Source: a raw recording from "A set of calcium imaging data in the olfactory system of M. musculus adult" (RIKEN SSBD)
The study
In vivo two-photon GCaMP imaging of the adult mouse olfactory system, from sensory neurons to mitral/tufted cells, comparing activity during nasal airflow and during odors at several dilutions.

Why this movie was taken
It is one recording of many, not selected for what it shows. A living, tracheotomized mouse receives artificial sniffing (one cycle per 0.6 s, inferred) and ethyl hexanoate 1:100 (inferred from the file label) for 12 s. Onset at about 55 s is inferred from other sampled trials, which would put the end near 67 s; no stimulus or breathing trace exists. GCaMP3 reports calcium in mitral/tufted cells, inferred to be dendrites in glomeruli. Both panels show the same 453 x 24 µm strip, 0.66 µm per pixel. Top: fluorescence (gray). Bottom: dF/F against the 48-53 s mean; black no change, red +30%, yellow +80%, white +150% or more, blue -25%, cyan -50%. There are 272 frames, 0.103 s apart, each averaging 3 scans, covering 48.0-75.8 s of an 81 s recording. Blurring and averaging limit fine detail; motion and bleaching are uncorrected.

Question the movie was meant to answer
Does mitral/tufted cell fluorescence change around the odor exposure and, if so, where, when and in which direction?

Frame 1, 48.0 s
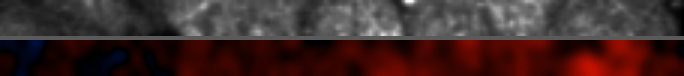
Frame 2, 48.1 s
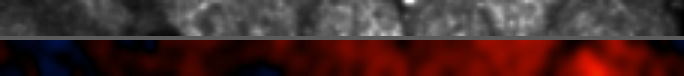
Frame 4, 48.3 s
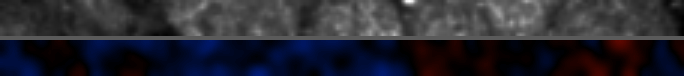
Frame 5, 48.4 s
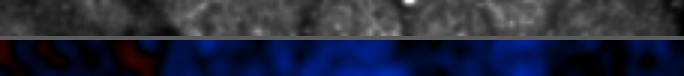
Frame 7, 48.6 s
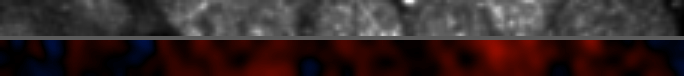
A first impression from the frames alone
A glomerulus nearly blind to airflow gives the strongest odor response. Seen: the inner part swings by only about 6% with each pre-odor sniff while the adjacent outer part swings by about 20%. During odor the order reverses: the inner part reaches nearly +140% by 55.9 s and the outer part is far weaker. Established: airflow can activate some sensory neurons through machinery shared with odor transduction. Inference: mechanical and odor sensitivity may vary independently between receptor types, or interneurons may mask a real airflow input. The split also supports two glomeruli within the third patch.

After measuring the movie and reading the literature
Airflow rhythm does not predict odor response
In one patch of a mouse's olfactory bulb, in four of four recordings, one unit followed the rhythm of plain air weakly but gave the largest early odor response, while its neighbor followed air strongly and answered the odor less; why is untested.

The cause of this contrast is untested: no recording of sensory axons, altered airflow or blocked inhibition was offered. What follows is one pair of units seen in four recordings.

A glomerulus gathers sensory axons of one receptor type; its mitral/tufted dendrites can be driven by odor and by airflow acting on mechanosensitive sensory neurons (established). The first reader proposed that half of one patch is nearly blind to airflow yet gives the strongest odor response.

The contrast is real. In air the inner part swings 8.5-12.3% with each sniff and the outer 25-30%; inner is smaller in 40 of 40 sniffs. Once odor arrives inner exceeds outer in 80 of 80 sniff windows. In the first two seconds it rises 153-189%, against 67-87% in outer and at most 103% elsewhere, and raw peaks keep this order. Saturation, motion and the averaging of three scans do not account for it (averaging by inference).

The wording overreaches. The inner unit is weakly locked to air, not blind: locking beats every frequency above 1 Hz in 4/4, although slower fluctuations exceed it in one recording. It is the top unit in 40 of 40 early odor windows but 58 of 80 overall; later G1 or G3 lead. G1 locks to air still less.

The parts are very probably separate glomeruli: locking, phase and odor response step at one boundary in 4/4. Against complete separation, their residual fluctuations correlate at 0.36 and 0.39 in two recordings, and near zero in two.

In air the inner unit also fluctuates irregularly, its halves together (r 0.82-0.92), and this fades after odor. During odor the locked component grows about 4-7 fold, so the indicator can follow sniffs. But irregular fluctuation persists during odor, hardly changed in one recording, so I do not claim a switch from irregular to locked activity.

The likeliest cause, an inference, is weak sniff-timed sensory drive from airflow with strong drive by this ester (about 55%). Masking inhibition (25%) and intrinsic or centrifugal activity (20%) remain. Independence of mechanical and odor sensitivity across receptor types cannot be judged from six units in one field.

Little is surprising. PMC13116878 summarizes airflow responses as glomerulus-specific and present in about half of glomeruli at the axon level, and a third of monitored rat bulb units were not synchronized with respiration. What remains is one worked example of reversed order in neighbors. The probable source paper could not be opened and may show it. I score it as an ordinary new case of a known kind.

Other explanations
1. Inhibition masks a real airflow input to the inner unit, about 25%. For: locked component lags outer by 100-139 ms. Against: tonic activity carries little sniff imprint. Not tested.
2. Intrinsic or centrifugal activity sets the inner unit's air-state signal, about 20% as main cause. For: glomerulus-wide irregular fluctuation; rat M/T spontaneous activity survives nerve block. Against: raw locked amplitude is itself 0.21-0.33 of outer, so it is not merely hidden.
3. Dendrites at different phases cancel, below 3%. 4 um blocks have phase coherence 0.97, largest block 14.8%, below the outer minimum 20.7%. Cancellation finer than 4 um is untested.
4. Light spill from neighbors supplies the inner locking. Subtracting 6-25% of the outer trace does not abolish it (7.9-13.0% remains, lag 126-220 ms). The post-odor inner/outer ratio of 0.06-0.16 allows some spill.
5. Averaging, blur, excerpt. Three-scan means (0.103 s) damp a 0.6 s cycle equally in all units by about 5% (inference), so cannot make a three-fold difference. The 4 um blur and smoothing are far smaller than the units (about 28-36 um) and blur only the boundary. Baseline falls only in the 48-53 s excerpt; earlier airflow activity was not seen. Fluctuation faster than about 5 Hz may alias into irregular activity, not checked.
6. Denominator, offset, gamma: raw order holds; subtracting a dark value of 20 leaves locking 13-20% vs 36-38% and peak 308-412% vs 116-164%. The true offset is unknown.
7. Motion: pre-odor shift SD about 0.1 panel pixel, drift up to about 1.2 pixel after odor; below 3% for the contrast.
8. Residual odor from an earlier trial sustaining the inner baseline, about 10% for the tonic part. Inner baseline differs between recordings (49-59 units); trial order unknown.

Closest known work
NEAREST OPENED: PMC13116878 (opened, passages). Same: resting activity is glomerulus-specific and uniform within a glomerulus, with ongoing fluctuations; it summarizes airflow responses as varying by glomerulus and absent in about half at the axon level. Differs: in passages seen, airflow locking is not set against odor response in adjacent glomeruli. Left as new: only this one worked example of reversed order in a neighboring pair.
PMC3166066 (opened, passages): 67% of rat bulb units monitored synchronized with respiration, so active unlocked units are ordinary; no odor ranking.
PMC7378796 (opened, passages): OSN and M/T sniff-locking, OSN locking 'somewhat variable'; concerns timing and cell type.
PMC8059884 (opened, passages): spontaneous transients in a glomerulus without odor, and diverse inhalation-linked dynamics.
PMC3610170 (opened, passages): clean-air respiratory modulation also in areas not responding to odor, the converse dissociation.
PMC12236928 (opened): nothing on this contrast in passages found.
PMC4176944 and PMC4299258 were requested but not available: leads only.

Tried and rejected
Inner unit strongest throughout odor: rejected, top in 58 of 80 sniff windows. Inner unit least airflow-locked: rejected, G1 is lower. Irregular activity replaced by locked activity during odor: not supported, residual SD persists. A half-sniff rhythm: amplitude at 0.833 Hz varies 2.0-7.4% with inconsistent top frequencies in 6.6 s windows, not claimed. Phase cancellation at 4 um scale: rejected. Spill as sole source of inner locking: not supported. A check failed on a formatting error and was rerun as a check.

